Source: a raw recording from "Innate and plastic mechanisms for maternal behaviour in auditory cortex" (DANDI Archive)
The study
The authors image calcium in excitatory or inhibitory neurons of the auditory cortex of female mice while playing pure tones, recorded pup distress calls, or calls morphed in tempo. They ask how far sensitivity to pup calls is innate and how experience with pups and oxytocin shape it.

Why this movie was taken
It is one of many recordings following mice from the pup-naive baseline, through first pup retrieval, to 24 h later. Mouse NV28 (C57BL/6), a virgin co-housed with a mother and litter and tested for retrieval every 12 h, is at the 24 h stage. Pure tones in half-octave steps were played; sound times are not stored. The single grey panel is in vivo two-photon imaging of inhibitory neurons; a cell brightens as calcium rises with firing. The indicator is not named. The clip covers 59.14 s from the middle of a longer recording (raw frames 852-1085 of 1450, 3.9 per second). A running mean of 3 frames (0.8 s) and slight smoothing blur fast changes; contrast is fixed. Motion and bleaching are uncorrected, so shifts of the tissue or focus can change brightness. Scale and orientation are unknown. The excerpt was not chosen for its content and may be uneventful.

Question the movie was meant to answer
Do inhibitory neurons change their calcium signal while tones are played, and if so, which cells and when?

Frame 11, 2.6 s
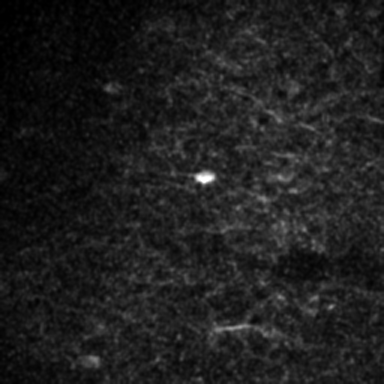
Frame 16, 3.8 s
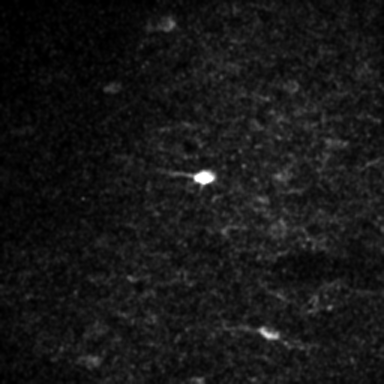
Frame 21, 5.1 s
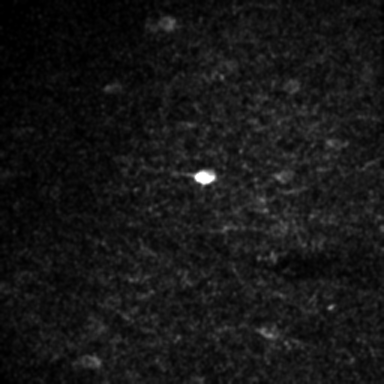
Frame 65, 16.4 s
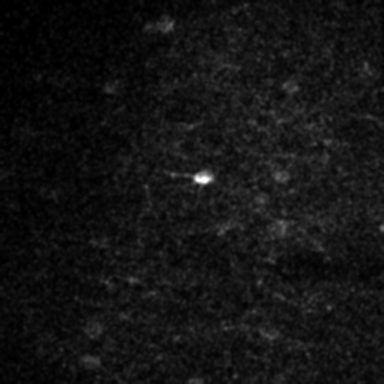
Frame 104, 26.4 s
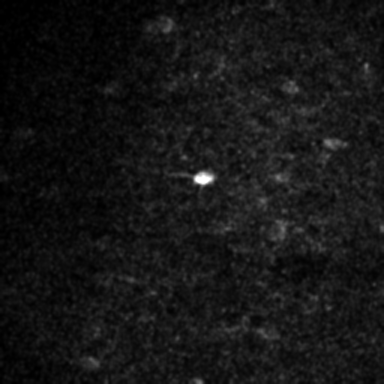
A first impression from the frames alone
Bipolar cell's dendrite and soma dissociate: the dendrite lights in strong surges with a silent soma, while the soma fires after weak ones. Frames: the branched dendrite is strongly lit at 2.6, 7.4, 48.9 and 53.8 s. The soma stays near rest at 7.4, 48.4 and 53.5 s, yet shines with a clear rim at 13.3 and 59.1 s, when the mesh barely rises. At 2.3-3.3 s both occur, dendrite first, so the relation is not a simple inversion. Established: synaptic input and local dendritic events can raise dendritic calcium without somatic spikes. Inference: strong network input may recruit enough perisomatic inhibition to veto spikes, and weaker input may let the cell fire. An overlapping neurite of another cell, or an axial shift that samples the dendrite better, remains possible.

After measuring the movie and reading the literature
The dendrite and cell body are probably separate cells
A nerve fibre that seemed to light up without its cell body most likely belongs to another cell and passes beside it, though no depth images exist to prove this.

What could not be tested comes first. There is no depth stack, no full-length recording and no sound timing, and the neurite's parent cell was not found. All that follows concerns one cell and one neurite in a 59 s excerpt.

The first reader saw an inhibitory neuron whose dendrite flares while its soma is quiet. The signals do part: in 6 of 7 neurite surges the soma barely changes, and in 1 of 7 it fires. With shared neuropil removed, neurite and soma are uncorrelated (partial r=0.02).

The anatomy argues against one cell. The cell's own left process, seen in soma events, lies below the bright neurite: ridge y 328.1-328.5 in 3 of 3 soma events against 325.6-326.8 in 7 of 7 surges. The separation is complete in three of four stretches, the most extreme of 120 relabelings, though three soma events allow no smaller p than 0.008. The same measurement on a single process gives 0 +/- 0.35 px, and frame displacement is at most 0.15 px. A branch passes the upper edge of the soma and rises in 7 of 7 surges but little in soma events.

Other measurements went the other way. At the far left (x 216-226) there is no offset. The neurite ROI rises 3.7 quiet-SD in the 59.1 s soma event. The soma's lower-left edge brightens in all seven surges, so a join there, or two dendrites of one cell, is not excluded. The branch's tie to the neurite is mostly shared mesh signal. I put a separate neurite at 85%.

The processing matters. A single plane projects about the depth of focus, so overlap of processes is expected and is the explanation I favour. The 3-frame mean blurs timing to about 0.8 s, and smoothing blurs neighbouring lines together, which would hide rather than create an offset. The excerpt is why there are only three soma events.

Why would they alternate? Surges fall on a 5.12 s grid and the mesh repeats after nine slots (r=0.97; 0.91 in another tone recording of this mouse). A repeating nine-tone set with different preferences is my inference. Slot 2 drove the soma in both passes, but slot 0 in only one of two. An inhibitory veto was not tested. Some axial movement is possible, since the bright cell dims in surges, but the ridge does not move with that dimming.

The source paper could not be opened. Contamination by neighbouring dendrites is already described (PMC8815790); this adds one example.

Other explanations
1. True dissociation within one cell (local dendritic events, perisomatic veto): about 10%. For: traces are independent, processes touch in projection, surges also light the soma's lower-left edge, neurite ROI rises 3.7 SD at 59.1 s. Against: ridge offset, passing branch. A cell with two left dendrites, only one of them invaded by spikes, would also give the offset and is not excluded. Veto itself was not tested.
2. Axial movement samples the neurite better in surges: about 3% as sole cause. For: the bright cell, c1 and c8 often dim at surges. Against: ridge position is independent of bright-cell dimming in quiet frames; that cell also dips in slots without a surge.
3. Neuropil haze: about 1%; a sharp branched process survives background subtraction.
4. Display or splice artefact: under 1%; signals rise and decay over several frames with different time courses in the same frames.

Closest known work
Nearest: PMC8815790 (opened): false transients in two-photon traces come from neighbouring dendrites or axons and are recognised by a spatial profile that does not match the cell. Same problem and same kind of test; what is left as new is only one more example, in a bipolar auditory cortex interneuron.
PMC5519560 (opened): V1 neuropil responses are stronger and more reliable than neighbouring somata; same pattern, other sense and labelling. PMC6338468 (opened): neuropil precedes somatic events in striatal cholinergic interneurons; other region, longer lag. PMC9640570 (opened): branch-specific dendritic spikes in hippocampal PV cells with 3D tracing, the evidence lacking here. PMC6974354 (opened): layer 5 tuft events nearly always seen in the soma; pyramidal, an analogy only. PMC4460767 (opened, passages): auditory VIP tone tuning by spikes. PMC6664352 (abstract only): review of somatic, axonal and dendritic calcium.

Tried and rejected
The 'link' ROI between neurite and soma mixes both sources (partial r with soma 0.52 against 0.02 for the neurite alone), so it cannot settle continuity. Residual correlation to find the neurite's parent showed only the segment itself. The up-branch correlates 0.70 with the neurite but only 0.23 once the mesh is removed, so that number alone is weak. The ridge offset fails at x 216-226. Landmark c5 and c6 centroids scatter by 1-2 px and are poor motion controls. Finding the cell in the naive recording failed.

